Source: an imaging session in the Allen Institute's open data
# Running amplifies what the middle layers of visual cortex see, quiets them on a blank screen, and partly wears off

Forty minutes into this recording, the mouse began to run while photographs flashed in front of it. Activity among 1,671 excitatory neurons in its primary visual cortex more than doubled. Ten seconds later the photographs ended and the mouse kept running. The same neurons now fell almost silent, far below their usual level in a resting animal facing a blank screen.

The rest of the session bears out that episode. Running strengthened cortex that had something to look at and quietened it when the screen was empty. The boost was larger in deeper cells, and about half of it wore off within half a minute while the mouse ran on. By accident the session also caught the eye apparently closing for over a minute, during which a different set of cells became active.

## The circuit and the experiment

Primary visual cortex receives signals from the eye through the thalamus. They arrive mainly in layer 4 and pass upward to layers 2 and 3. Inhibitory interneurons regulate this flow, as do acetylcholine and noradrenaline, which are released when an animal becomes alert or moves.

This session, from the Allen Institute's V1 Deep Dive project, sampled six planes from 242 to 322 µm deep, roughly where layer 3 meets layer 4, in a patch about 400 µm wide. The animal was a 135-day-old female whose excitatory neurons made the calcium indicator GCaMP6s. Each plane was imaged six times a second for 53 minutes. Many neurons appeared in several planes and are counted once.

The head-fixed mouse had no task. It saw drifting gratings that either filled the screen or were confined to a 30° window, as well as flashed light and dark spots, photographs, a film and a grey screen, which I assume also filled the gaps between blocks. It ran 27% of the time, at a median of 41 cm/s, in 22 runs (counting across pauses shorter than 20 seconds).

The basic visual properties were ordinary. The tissue began to respond roughly 60–80 ms after a grating appeared. Of all cells, 55% distinguished among full-screen gratings and 32% had a receptive field, a preferred patch of screen, that spots could reveal.

"Activity" below means a cell's fluorescence above its baseline, in percent, after removing the glow of the surrounding fibres, or neuropil. Where it matters I add a more conservative measure, calcium events, which ignores slow changes. All numbers come from this one mouse unless another study is named.

## 1. The screen decides whether running excites or suppresses

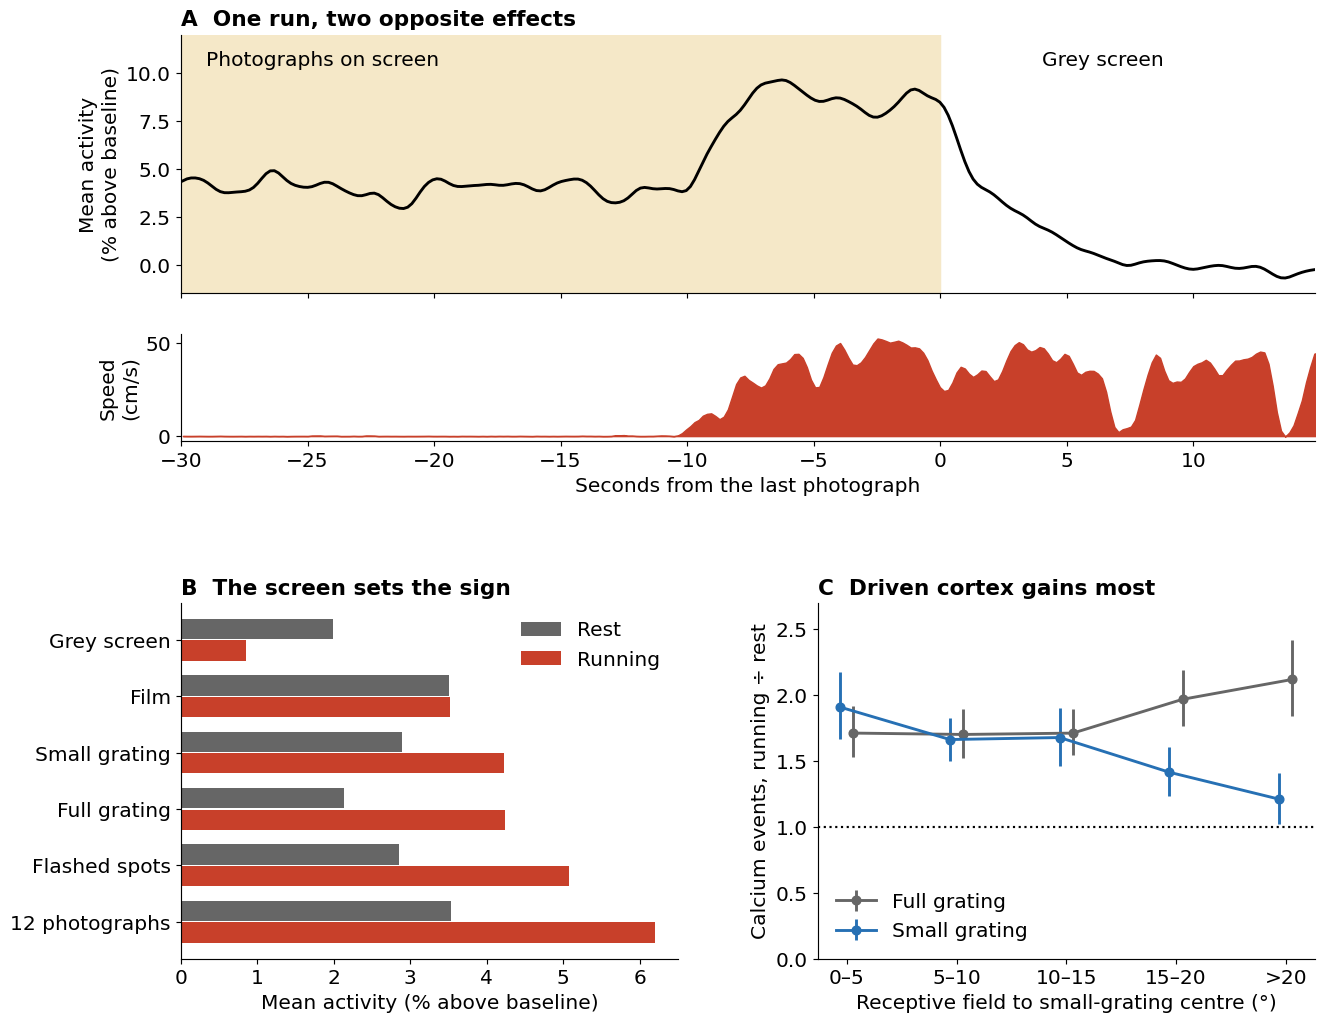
Panel A shows the opening episode and panel B the averages. Running multiplied population activity by 2.1 during full-screen gratings, 1.5 during small gratings, and about 1.75 during flashed spots or a repeating set of 12 photographs. On the grey screen it multiplied activity by 0.44. All five stretches of running on grey were quieter than the rest before and after them. The film, with no net change, is an exception taken up in finding 3.

The two effects together made seeing stand out from not seeing. At rest, spots produced 1.5 times the activity found on grey. During running they produced about six times as much, or three times by the event measure.

Different degrees of arousal are an unlikely explanation, because the pupil's area grew 1.8-fold with running on both kinds of screen. The eyelids also opened about a fifth wider, so some of either effect could begin in the eye. But this was not simply the microscope image brightening or dimming. Large, fast calcium transients doubled during gratings, from 0.46 to 0.94 per cell per minute, and halved on grey, from 0.38 to 0.19. The event measure gave smaller effects with the same signs: 1.5 to 1.7 with stimuli and 0.73 on grey.

The boost is well known, but the suppression is not universal. [Pakan and colleagues (2016)](https://pmc.ncbi.nlm.nih.gov/articles/PMC5030095/) found that running raised the activity of layer 2/3 excitatory cells even on a grey screen. They also found that it recruited several classes of inhibitory cell. A plausible reading here is that running increases both inhibition and responsiveness, so that cells with visual input come out ahead and cells without it lose. Neurogliaform interneurons are one candidate: a [preprint by Huang and colleagues (2024)](https://pmc.ncbi.nlm.nih.gov/articles/PMC11247929/) reports that silencing them increases spontaneous activity during running. No interneurons were recorded in this session.

## 2. The boost dwindles beyond the edge of the stimulus

Receptive fields shifted by about 5° for every 100 µm of cortex, and the small grating happened to cover only one side of the imaged patch. Among cells representing its centre, 74% were tuned to it. Among cells representing positions more than 20° away, only 8% were. Stimulated and largely unstimulated cortex could thus be compared at the same instant, in the same behavioural state, though over only four runs.

Running raised the activity of the 674 cells within 10° of the centre by a factor of 1.66 (95% interval 1.49–1.84), and their calcium events by 1.8. The distant cells gained little: their events rose by a factor of 1.2 (1.0–1.4; panel C above), and their activity by 1.1–1.2 within each block of trials. They were capable of more, since running doubled their events when the grating filled the screen. Nor were they suppressed, as they were on grey, perhaps because the grating still gave them some weak input. A state signal that presumably reaches the whole area therefore had effects that differed within a few hundred micrometres, according to local input.

More stimulus did not mean more activity, however. In the central cells at rest, a full-screen grating produced only 40% of the activity that the small one did. This is surround suppression, usually attributed to inhibition recruited from neighbouring cortex. Of 535 tuned central cells, 47% responded at least twice as strongly to their best small grating as to their best large one, and 22% did the reverse.

[Ayaz and colleagues (2013)](https://pmc.ncbi.nlm.nih.gov/articles/PMC3661981/) found that running markedly weakens surround suppression. Here the relief was modest at best. The 40% rose to 52% during running, and the event measure showed no change (60% against 59%). Escape from the surround probably explains only a small part of the boost in these cells.

## 3. The boost fades while the mouse keeps running

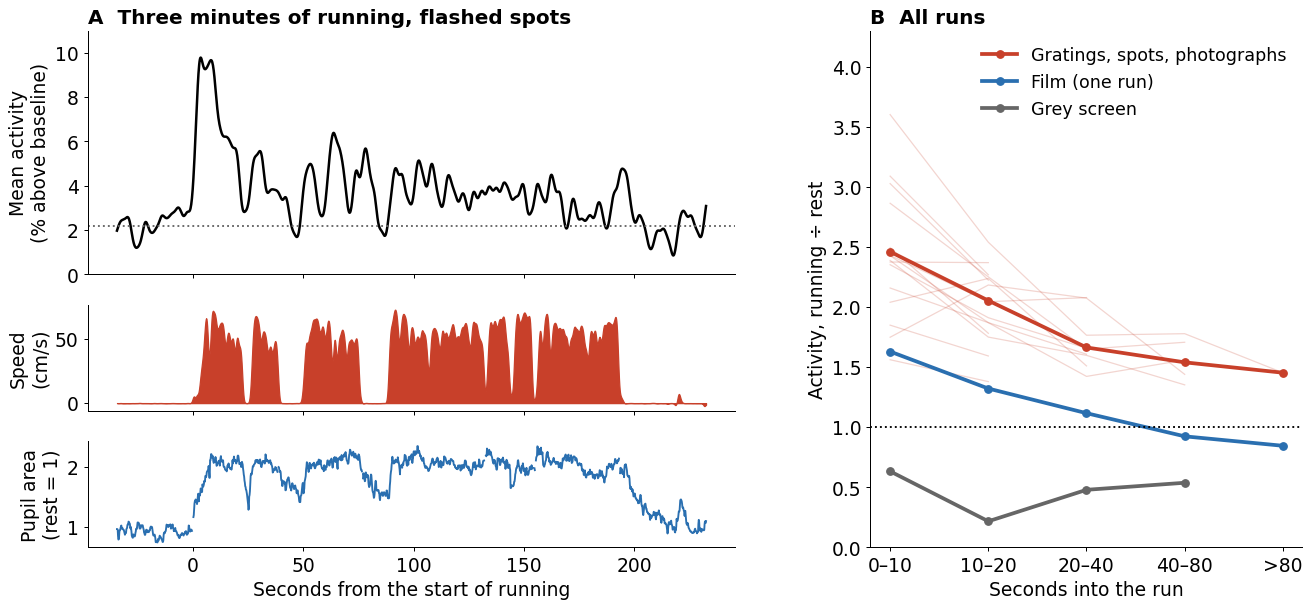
During the longest run, over three minutes with brief pauses, activity leapt from a resting 2.2% to 9.1% in the first ten seconds. In the last minute it averaged 3.4%, although the mouse was running faster, 55 against 40 cm/s, and its pupil was slightly wider (panel A).

Other runs behaved alike (panel B; faint lines are single runs). With gratings, spots or photographs on the screen, activity was 2.5 times the resting level in the first ten seconds and 1.7 times at 20–40 seconds. It approached a plateau near 1.5 with a time constant of roughly 10–25 seconds, depending on the measure of activity. Ten of the eleven long runs with a patterned screen declined, and the decline was unchanged at matched speeds. The suppression on grey showed no comparable fading.

Short rests did not restore the surge. During spots, three restarts after pauses of 11–14 seconds reached about 4–5% activity, whereas three fresh starts reached 7–9%. When the mouse stopped for longer, the cells were back near their resting level within about six seconds, while the pupil still held about half of its dilation. Neither speed nor pupil size alone specified the state of this circuit.

The film remains partly unexplained. Nearly all running during it belonged to one long run, in which activity slid from 1.6 to 0.84 times the resting level, well below the plateau for other stimuli. The cells were already just as active in the ten seconds before that run, when the film had only begun. The slide may therefore reflect adaptation to the repeating film as much as a fading boost.

Other work offers a mechanism for the fading. Noradrenaline axons in cortex become active at the start of walking and then decline, whereas acetylcholine axons and the pupil stay engaged throughout ([Reimer and colleagues, 2016](https://pmc.ncbi.nlm.nih.gov/articles/PMC5105162/)). Voltage imaging likewise shows visual cortex depolarizing at the start of a run and then hyperpolarizing ([Shimaoka and colleagues, 2018](https://pmc.ncbi.nlm.nih.gov/articles/PMC5883328/)). My guess is that the surge reflects noradrenaline and the plateau acetylcholine. Adaptation within cortex, or in a retina suddenly given more light by the widening pupil, could produce a similar curve.

## 4. Which cells gain depends on what is shown

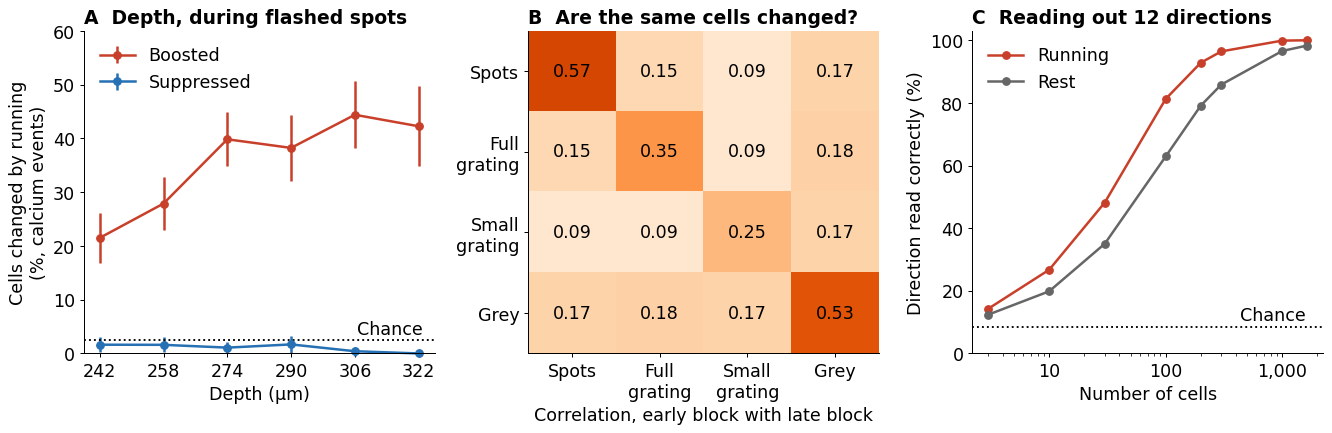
The doubling of the average hides very unequal changes. During either spots or full-screen gratings, running significantly boosted 29% of cells, where chance would give 2.5%. A tenth of the cells supplied about half of all the added activity. On grey, running boosted only 6% and suppressed 26%, or 22% by the event measure.

Few cells were convincingly suppressed while a stimulus was showing. Fluorescence dipped in 8–10%, but calcium events fell in only 1–3%, about the chance level. Most of those dips probably come from removing a neuropil glow that itself brightens with running.

Running mostly scaled up existing preferences. In tuned cells, activity during the preferred full-screen grating rose from 20% to 38%, while activity during the perpendicular grating rose only from 0.9% to 2.5%.

A cell's change with running was repeatable for a given screen. Between blocks of spots about 20 minutes apart it correlated at 0.57, and between grey periods at 0.53. Gratings, sampled with fewer running trials per pattern, gave 0.25–0.35. Between different kinds of screen the correlation was only 0.09–0.18 (panel B). Across the two gratings, the spots and the 12 photographs, 59% of cells were boosted at least once but fewer than 2% every time.

This argues against a large, fixed class of running cells. It is what a shared rise in responsiveness would produce if it showed up mainly in whichever cells the current image brought near firing threshold. The correlations between screens were all positive, so cells may also carry a small bias of their own, though in calcium events little of it extended to grey.

## 5. Eighty micrometres of depth double the share of boosted cells

Running during spots boosted 17% of cells in the shallowest plane and 40% in the deepest. Calcium events agreed, at 22% and 42%, with most of the change in the upper 30 µm and suppression rare at every depth (panel A above). Across stimuli, running multiplied the rate of large transients by 1.7 in the upper two planes and by 2.5 in the lower two. The deeper cells gained more in 16 of 17 runs.

A brain that shifts vertically during running could fake such a gradient. However, neurons visible in two adjacent planes kept the same relative brightness in both, to within about 2% on average, whether the mouse ran or rested. The gradient also held among cells with equally clear signals, and in the size of the event boost, though more weakly (1.4 against 1.7). It was faint for small gratings, and cells at any one depth varied widely.

Deeper cells probably receive more direct thalamic input, so they may inherit a boost that is already present in the thalamus, while shallower cells meet more running-related inhibition. This is a guess. The layer boundary was not verified, and Pakan and colleagues found no significant difference between layers 2/3 and 4.

Sideways, there was little order beyond the map of visual space. Cells 25–50 µm apart differed in preferred orientation by 44°, exactly as random pairs did. Trial-to-trial fluctuations were weakly shared, with correlations of 0.015 at that distance and 0.009 beyond 300 µm. Among near neighbours they fell from 0.019 within a plane to 0.006 across the full depth. These values are probably low estimates, since removing the neuropil also removes some real shared activity; calcium events gave 0.06 for near pairs and 0.04 for distant ones.

## 6. Running halves the number of cells needed to read the stimulus

Single cells said little on a single trial, but their information added up. The direction of a full-screen grating, one of twelve, could be read on held-out trials with 23% accuracy from 10 random cells, 70% from 100 and 99% from all of them. Chance was 8%. Reaching 75% took about 170 cells at rest and about 80 during running (panel C above). A cruder read-out needed more cells, about 300 and 135, but the twofold saving remained.

The benefit largely outlasted the surge. One hundred cells scored 63% at rest, 85% in the first ten seconds of a run and 79% after twenty seconds, although the last two figures rest on only 21 and 24 trials. The modest, sustained part of the boost may be enough to lift weak responses clear of the noise.

The cells also reported running itself. From two seconds of activity, 100 cells distinguished running from rest with 78% accuracy and the whole population with 93%, against 50% by chance. Slow optical changes may help, however: with calcium events alone, the two accuracies fell to 64% and 75%. A pattern learned during visual stimulation carried over only partly to grey, where total activity moved the opposite way.

## 7. A different population takes over as the eye closes

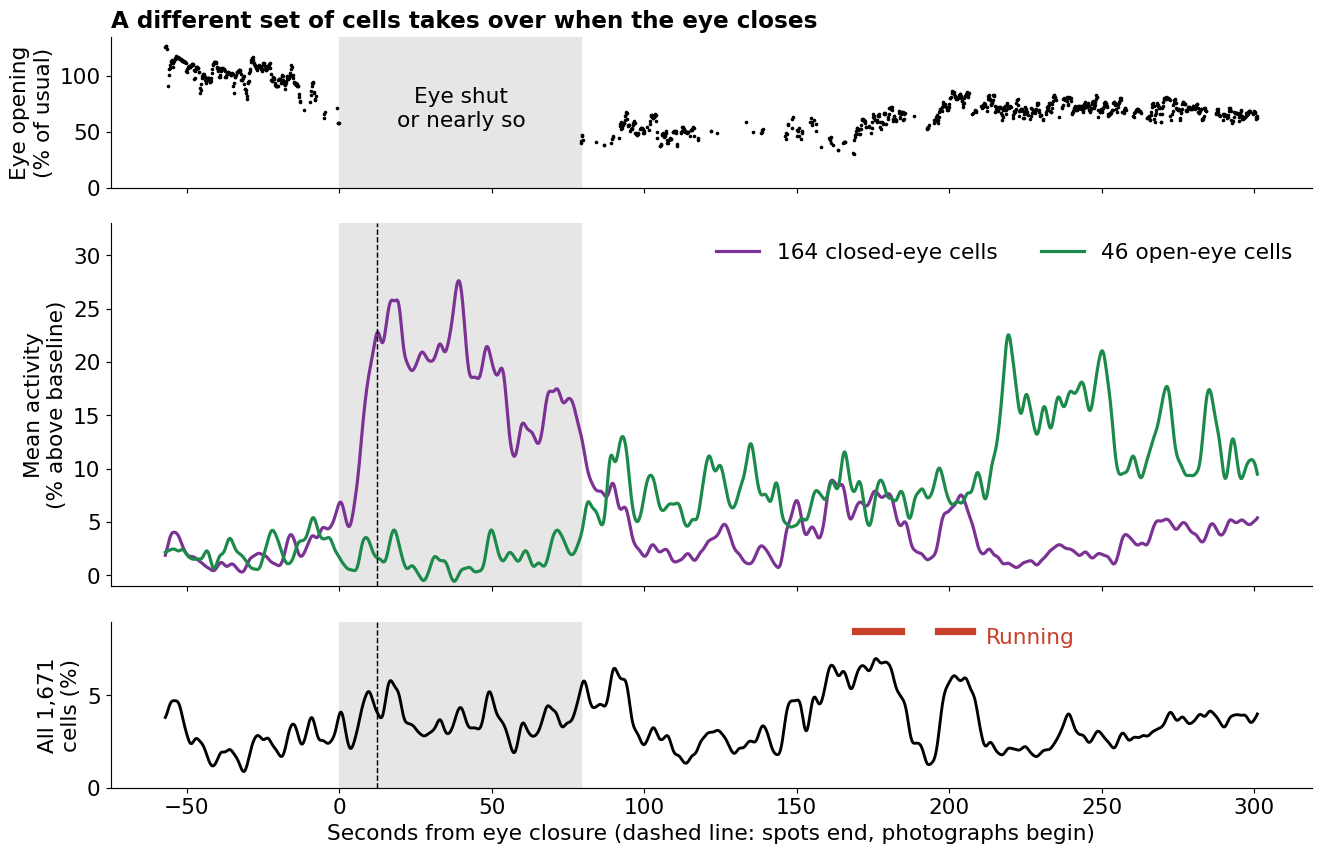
About a minute after its longest run, the mouse sat still and its eyelids narrowed until the camera lost the eye for 79 seconds. I take the eye to have been shut or nearly so. The screen carried on, with spots and then photographs.

The cortex did not go quiet. Mean activity was 3.6% during the closure and 3.0% during later rest with the eye mostly open and the same photographs showing. What changed was which cells were active. A group of 164 cells, a tenth of the population and present at every depth, switched on within about ten seconds and stayed on until the eye partly reopened. In stretches not used to identify them, they averaged 16% with the eye closed and 4% with it open, and their large transients were four times as frequent with it closed. They rose before the photographs began, so the change of stimulus did not start their activity.

Another 46 cells, which favoured photographs, had been quiet before the closure and simply stayed so when the photographs arrived. They averaged 2% with the eye closed and 12% once it was mostly open.

Some vision survived. The neuropil still followed the three-per-second picture changes, at a third of its open-eye amplitude. The population identified which of 118 photographs was showing on 12% of presentations, against 18–32% after reopening and under 1% by chance.

The closed-eye cells were not simply those that prefer an empty screen. Such cells existed: 119 neurons, 7% of the total, favoured grey early in the session and were still three times as active on grey as during stimuli later on. Only 11 cells belonged to both groups, the overlap expected by chance.

My guess is that the lids, or a slit between them, turned the screen into dim, blurred flicker. That would drive cells that prefer coarse changes in brightness, while releasing them from inhibition normally evoked by fine detail. Drowsiness or irritation of the eye could also be responsible. It happened once, an earlier half-closure during the film did not recruit these cells, and the eye video was not available to check.

## What this circuit appears to do

At rest, this patch of cortex stayed active within about a twofold range whether it faced gratings, photographs, a grey screen or, apparently, its own eyelid. The input largely determined which cells carried that activity. Running made the total amount depend much more on visual drive, especially in deeper cells and in the first seconds after setting off.

If this holds in other animals, no single number describes the effect of running on visual cortex. In this one population it ranged from a halving to a fourfold rise, depending on what the cells were looking at and how long the mouse had been moving.

